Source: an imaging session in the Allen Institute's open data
# One set of cells for the picture, another for the blank after it: primary visual cortex in a mouse that would not stop running

A picture flashes for a quarter of a second and the screen goes grey. In this patch of mouse visual cortex, the response does not end there. Sixteen excitatory cells fired while their favourite picture was on the screen. Ten others fired once theirs had gone, the slowest peaking nearly 400 ms later. Two nearly separate groups of cells thus carried the picture's identity in turn, and the second group was still carrying some of it when the next flash arrived.

The mouse supplied a second surprise. It had nothing to do and nothing to earn, and it ran 1.2 km in the hour. Yet it often braked hard when either of two particular pictures appeared, although neither was the picture that drove this patch of cortex hardest.

## The circuit and the experiment

The cells lay 175 µm deep, in layer 2/3 of primary visual cortex. Excitatory neurons in this layer combine input from layer 4 with local excitation, local inhibition and feedback, and send the result to higher visual areas. Each looks at a small part of the scene. Here they made the calcium indicator GCaMP6f, which brightens when a cell fires, and were imaged 31 times a second. The field yielded 49 profiles, called cells below, although about six look more like dendrites. Response sizes are percentage rises in fluorescence. Timings are corrected for the indicator's slow decay.

The mouse, a five-month-old male, had been trained to lick for water when a repeating picture changed. On this day the spout was withdrawn. The eight natural pictures, numbered 1 to 8 here, were not its training set, and it had seen them in only two earlier sessions. Each flash lasted 250 ms and was followed by 500 ms of grey. A picture typically ran for 12 flashes before another replaced it. The hour held 351 changes and 171 omitted flashes. Five minutes of grey screen came before and after, and a short film closed the session.

The mouse was running 96% of the time, at a median of 32 cm/s, so everything below describes a running cortex. Unexpectedly, its pupil tended to widen when it slowed (correlation with speed −0.47). Only in its one long rest, of 12 seconds, did the pupil shrink markedly, as it usually does in a resting mouse. All measurements come from this one session. Other work and guesses are marked as such.

## 1. A few specialists carry most of the picture information

Twenty-six of the 49 cells (53%) had a clear preference, meaning one that beat shuffled picture labels and exceeded 4% in size. Their tuning was narrow. In 21 of the 26, only one picture produced more than half the best response. On held-out trials, the runner-up picture drew a median of 21% of the favourite's response.

The work was shared very unequally. Three pictures were the favourites of 20 cells, while pictures 3, 7 and 8 had at most one cell each. One cell produced 30% of all detected activity during the hour (19% if calcium events are counted regardless of size), and four produced 52%. The typical selective cell gave a clear response to only 30% of the flashes of its favourite, but four dependable cells responded to at least 86%.

The number of cells needed to name a picture therefore depends on which cells are asked. From one flash and the grey after it, all 49 identified the picture on 85% of held-out trials, against 12.5% by chance. Random groups of 8, 16 and 32 cells reached 34%, 54% and 70%. The best six, chosen on separate trials, reached 70–75%. The 23 cells without a clear preference together managed only 21%.

Running, pupil, eye position and brain movement together identified the picture on 27% of trials, so behaviour cannot account for this code. The cells in turn gave a poor linear readout of running speed, capturing about 15% of its variance once picture identity was set aside.

Other work has found that a natural image can be read from a small number of strongly responding cells in this area (Yoshida and Ohki, 2020, Nature Communications). The probable mechanism is a high firing threshold, enforced by inhibition, which only a close match between picture and receptive field can cross.

## 2. A second group takes over when the picture disappears

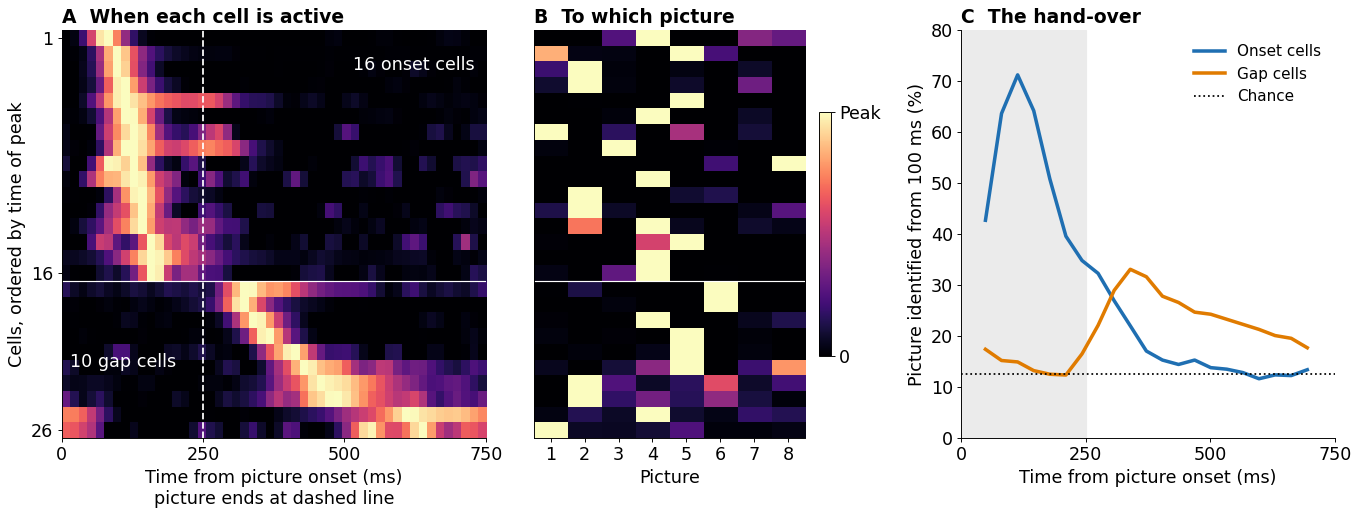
The selective cells fell into two groups in time (panels A and B, with one row per cell). Sixteen onset cells peaked 80–160 ms after their picture appeared. Most had subsided before it ended, and only two stayed strongly active throughout. Ten gap cells, 38% of the selective population, peaked in the grey interval, 70–390 ms after the picture vanished. The earliest gap cells mostly gave brief bursts, and the later ones gave longer, slower responses.

Gap cells reported which picture had gone. Eight of the ten responded above half their maximum after just one picture. Picture 6 was the favourite of two gap cells and of no onset cell, although it also drove the most active onset cell.

Information passed from one group to the other about 300 ms after picture onset (panel C). Over the whole flash, onset cells identified the picture on 76% of trials. In the last 200 ms of grey they were at chance, 13%. Gap cells scored 16% during the flash, 40% over the final 400 ms of grey, and still 26% in the last 200 ms, when the five slowest carried nearly all of the information. A readout that had learned the pattern during the picture scored only 14% in the grey. The later activity is a different pattern, and a weaker one.

Lingering indicator cannot produce this result, because fluorescence in gap cells rose after the picture ended. Nor is the signal borrowed from the neuropil, the mesh of fibres around the cell bodies. In nine of the ten gap cells, the swing in fluorescence was more than three times that of the surroundings.

The early gap cells are probably ordinary offset detectors. When a dark patch returns to grey, a cell sees local brightening, and that is a stimulus in its own right. The two cells that peak 300–400 ms later need a slower process. My guess is a rebound from inhibition that was specific to the picture. Nothing here shows that the mouse uses this trace as a memory.

## 3. Pictures silence some cells, and an omission leaves two of them running

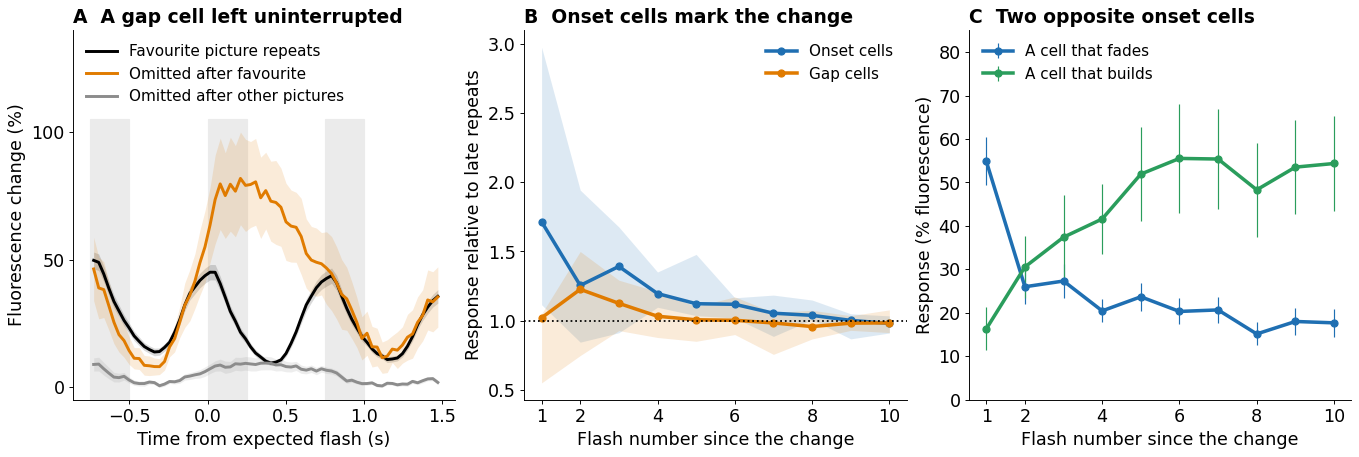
Four of the slower gap cells were reliably suppressed when a picture came on. Up to eight more cells showed weaker suppression, but that result depended on how the neuropil was discounted.

Three of the four were also active during the long stretches of plain grey screen. From 100 ms into a flash until its end, their detected activity fell below 3% of that grey-screen level. During the film, which has no blanks, it fell to 12% overall, although one cell kept half of its activity. Onset cells were the mirror image: on the long grey screen they produced about 1% of the activity they showed during the picture sequence.

One strong gap cell shows what suppression does (panel A). Its activity climbed through the grey after its favourite picture, until the next flash cut it off. When that flash was omitted, the cell carried on for several hundred milliseconds more.

This looks like a signal that an expected picture is missing. But the cell's activity during an omission was about seven times greater after its favourite than after other pictures, although the omission was equally unexpected in each case.

A second suppressed cell did ramp up through omissions, even after pictures other than its favourite. Its fluorescence climbed from about 3% above rest to 6% (p < 0.001). That is close to its average on the long grey screen, about 5%, so this cell need not have expected anything either. The other two suppressed cells faded during an omission. Among all the remaining cells only one rose reliably, and by less than 2%.

In this task, inhibitory VIP cells are known to ramp up between familiar pictures and through omissions, while such ramps are rare in excitatory cells (Garrett et al., 2020, eLife). The few excitatory ramps here have a simple probable explanation. Pictures recruit inhibition onto these cells, and an omission withholds it.

## 4. Onset cells mark a change, while most gap cells do not

The median onset cell responded 1.7 times as strongly to the first flash of its picture as to the fifth and later flashes (panel B above). Eleven of the 16 showed a reliable excess. About half of it was gone on the second and third flashes, when the ratio was 1.3–1.4. The neuropil, which pools many more neurons, responded 2.8 times as strongly to changes as to repeats. Movement does not explain the excess: on changes where running speed barely altered, the onset cells' ratio was still 1.5.

The median gap cell had a ratio of 1.0, a significant difference from the onset group (p = 0.016). Only one of the ten clearly favoured the first flash. Onset cells thus mix the picture's identity with its newness, while gap cells mostly report identity.

Four cells, two in each group, responded reliably less to the first flash than to later ones. The clearest grew from a 16% response to 56% by the sixth flash, over nearly four seconds (panel C above).

Synapses that weaken with use can reproduce the decline across repeats, and they have been proposed as the memory that solves this task (Hu et al., 2021, PLoS Computational Biology). The onset cells fit that account and needed no reward to show the effect. They also recovered a little after an omitted flash, to 1.2 times their repeat response. The cells that build up need something more. One possibility is that their inhibition tires faster than their excitation.

## 5. The mouse brakes for two pictures, and the size of the local response does not say which

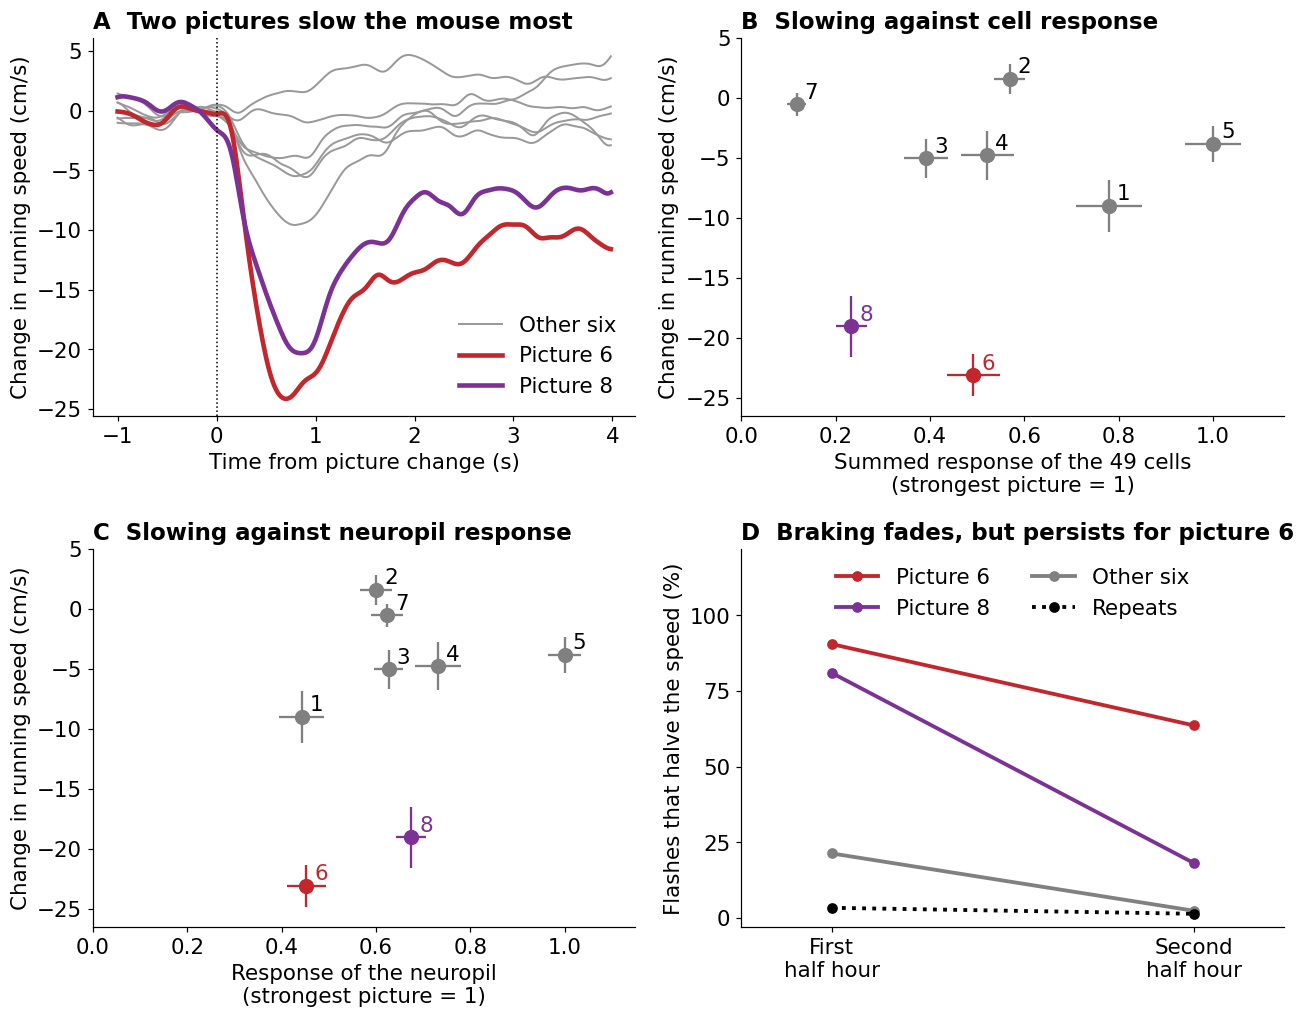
When the mouse was running, it lost at least half its speed within a second after 25% of picture changes. It did so after only 2% of late repeats, and after 2 of 157 omissions.

The arriving picture mattered greatly (panel A). Picture 6 triggered braking on 33 of 43 occasions and picture 8 on 21 of 43. The other six together did so on 29 of 248. From about 35 cm/s, the two effective pictures took off an average of 23 and 19 cm/s. Slowing began within about 200 ms and was deepest at 750 ms. Picture 6 also widened the pupil by 8%. Part of that was probably a reaction to its dark regions, since the pupil pulsed wider with each repeat.

The size of the local response did not predict which pictures would cause braking (panel B; rank correlation 0.17, p = 0.7), although eight pictures make a weak test. Picture 5 drove the cells hardest, with one cell supplying two-thirds of the total, and slowed the mouse by 4 cm/s. Picture 8 drew less than a quarter as much from these cells and slowed it by 19 cm/s. The patch as a whole did not neglect picture 8, which ranked third in the neuropil, at two-thirds of the response to picture 5. But the neuropil predicted braking no better (panel C; rank correlation 0.24).

Cortex and behaviour were not wholly unrelated. Among changes to the same picture, a larger onset response went with slightly more slowing, with correlations of 0.10 to 0.24 depending on the measure. Part of this link arose because both faded over the hour.

Braking fell from 38% of changes in the first half hour to 12% in the second, although the speed before changes stayed the same (panel D). Picture 8 lost most of its effect, while picture 6 still caused braking on 14 of its last 22 arrivals. The cells' response to changes also shrank, by a fifth to a third depending on the measure, but the onset cells' advantage for changes over repeats stayed at 1.7. The cortex went on marking changes that the mouse increasingly ran through.

Mice performing this task slow down after a change (Garrett et al., 2020), so the braking may be a trained habit that wanes without reward. Sudden light also causes an innate arrest, which involves the projection from visual cortex to the superior colliculus (Liang et al., 2015, Neuron). The strong dependence on the picture makes me suspect some such reaction to a visual feature, perhaps one outside the region these cells see. This session cannot separate the two accounts.

## 6. A small shift of the eye can switch a cell off

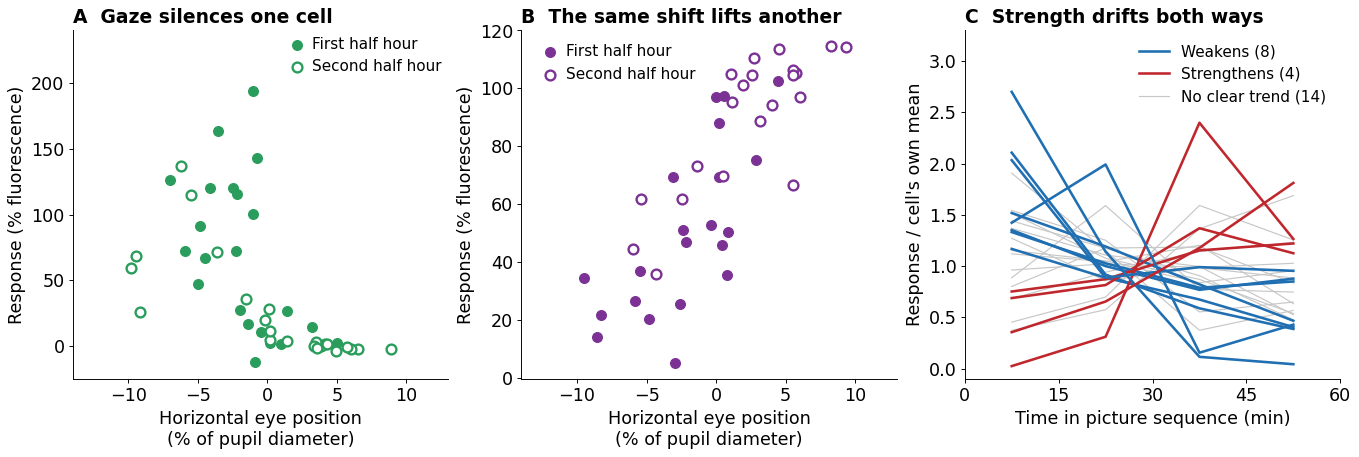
Much of what looked like unreliability in some cells depended on where the eye was pointing. The eye made about 110 abrupt horizontal shifts in the hour and drifted between them. A typical shift moved the pupil by a tenth of its own diameter, probably a few degrees of visual angle.

In 9 of the 26 selective cells, the response to the favourite picture depended on horizontal eye position, after allowing for speed, pupil size and elapsed time. When the eye record was shifted in time as a control, an average of 0.1 cells passed the same test. By comparison, running speed mattered for five cells and pupil size for two.

The effects could be very large (panels A and B, where each dot is one run of the favourite picture). The cell that built up over repeats averaged an 85% response in the third of trials with the eye furthest to one side. In the opposite third it gave essentially nothing. Across the same shift, another cell rose from 36% to 99%. Five cells fell and four rose, which a shared change in arousal would not readily produce. Allowing for brain movement left these relations intact.

The abrupt shifts provided a direct check. In 27 of the 35 that occurred while one of these cells' favourites was repeating, the response moved in the predicted direction within three flashes.

The probable mechanism is optical. Moving the eye slides an edge or texture into or out of a small receptive field, and the firing threshold magnifies the difference. On this account, such a cell prefers a particular fragment of a picture at a particular place on the retina.

## 7. Favourites hold while response strengths drift

Twenty-three of the 26 cells kept the same favourite in both half hours. The median correlation between a cell's early and late tuning was 0.98. The three that switched were two weak responders and one cell with two nearly equal favourites.

Strength was much less stable (panel C above). Twelve cells showed a trend over the hour that remained after allowing for horizontal gaze, speed and pupil. Eight weakened and four strengthened. Three onset cells lost about 70–80% of their response between the first and last quarter hours, while one gap cell more than tripled its own. Fading indicator or slipping focus is an unlikely general explanation. Resting brightness, which is mostly background light, changed by no more than about 6% in any of these cells. Neither it nor a cell's contrast with its surroundings predicted the trend, although a small shift in depth cannot be excluded.

The population code survived these changes. A readout learned in one half hour identified 81% of pictures in the other, against 85% when it learned from the whole session. Because most selective cells answer to a single picture, a cell can lose much of its strength and still point to the right answer.

Changes in behavioural state are known to contribute to apparent drift in visual cortex (Sadeh and Clopath, 2022, eLife), and eye position adds to that here. The remaining decline may be the start of familiarization, since familiar pictures evoke less excitatory activity than new ones (Garrett et al., 2020). That is a guess, and it would not explain the cells that grew. Testing it would mean following these same cells as the pictures become familiar, with the position of the eye taken into account.

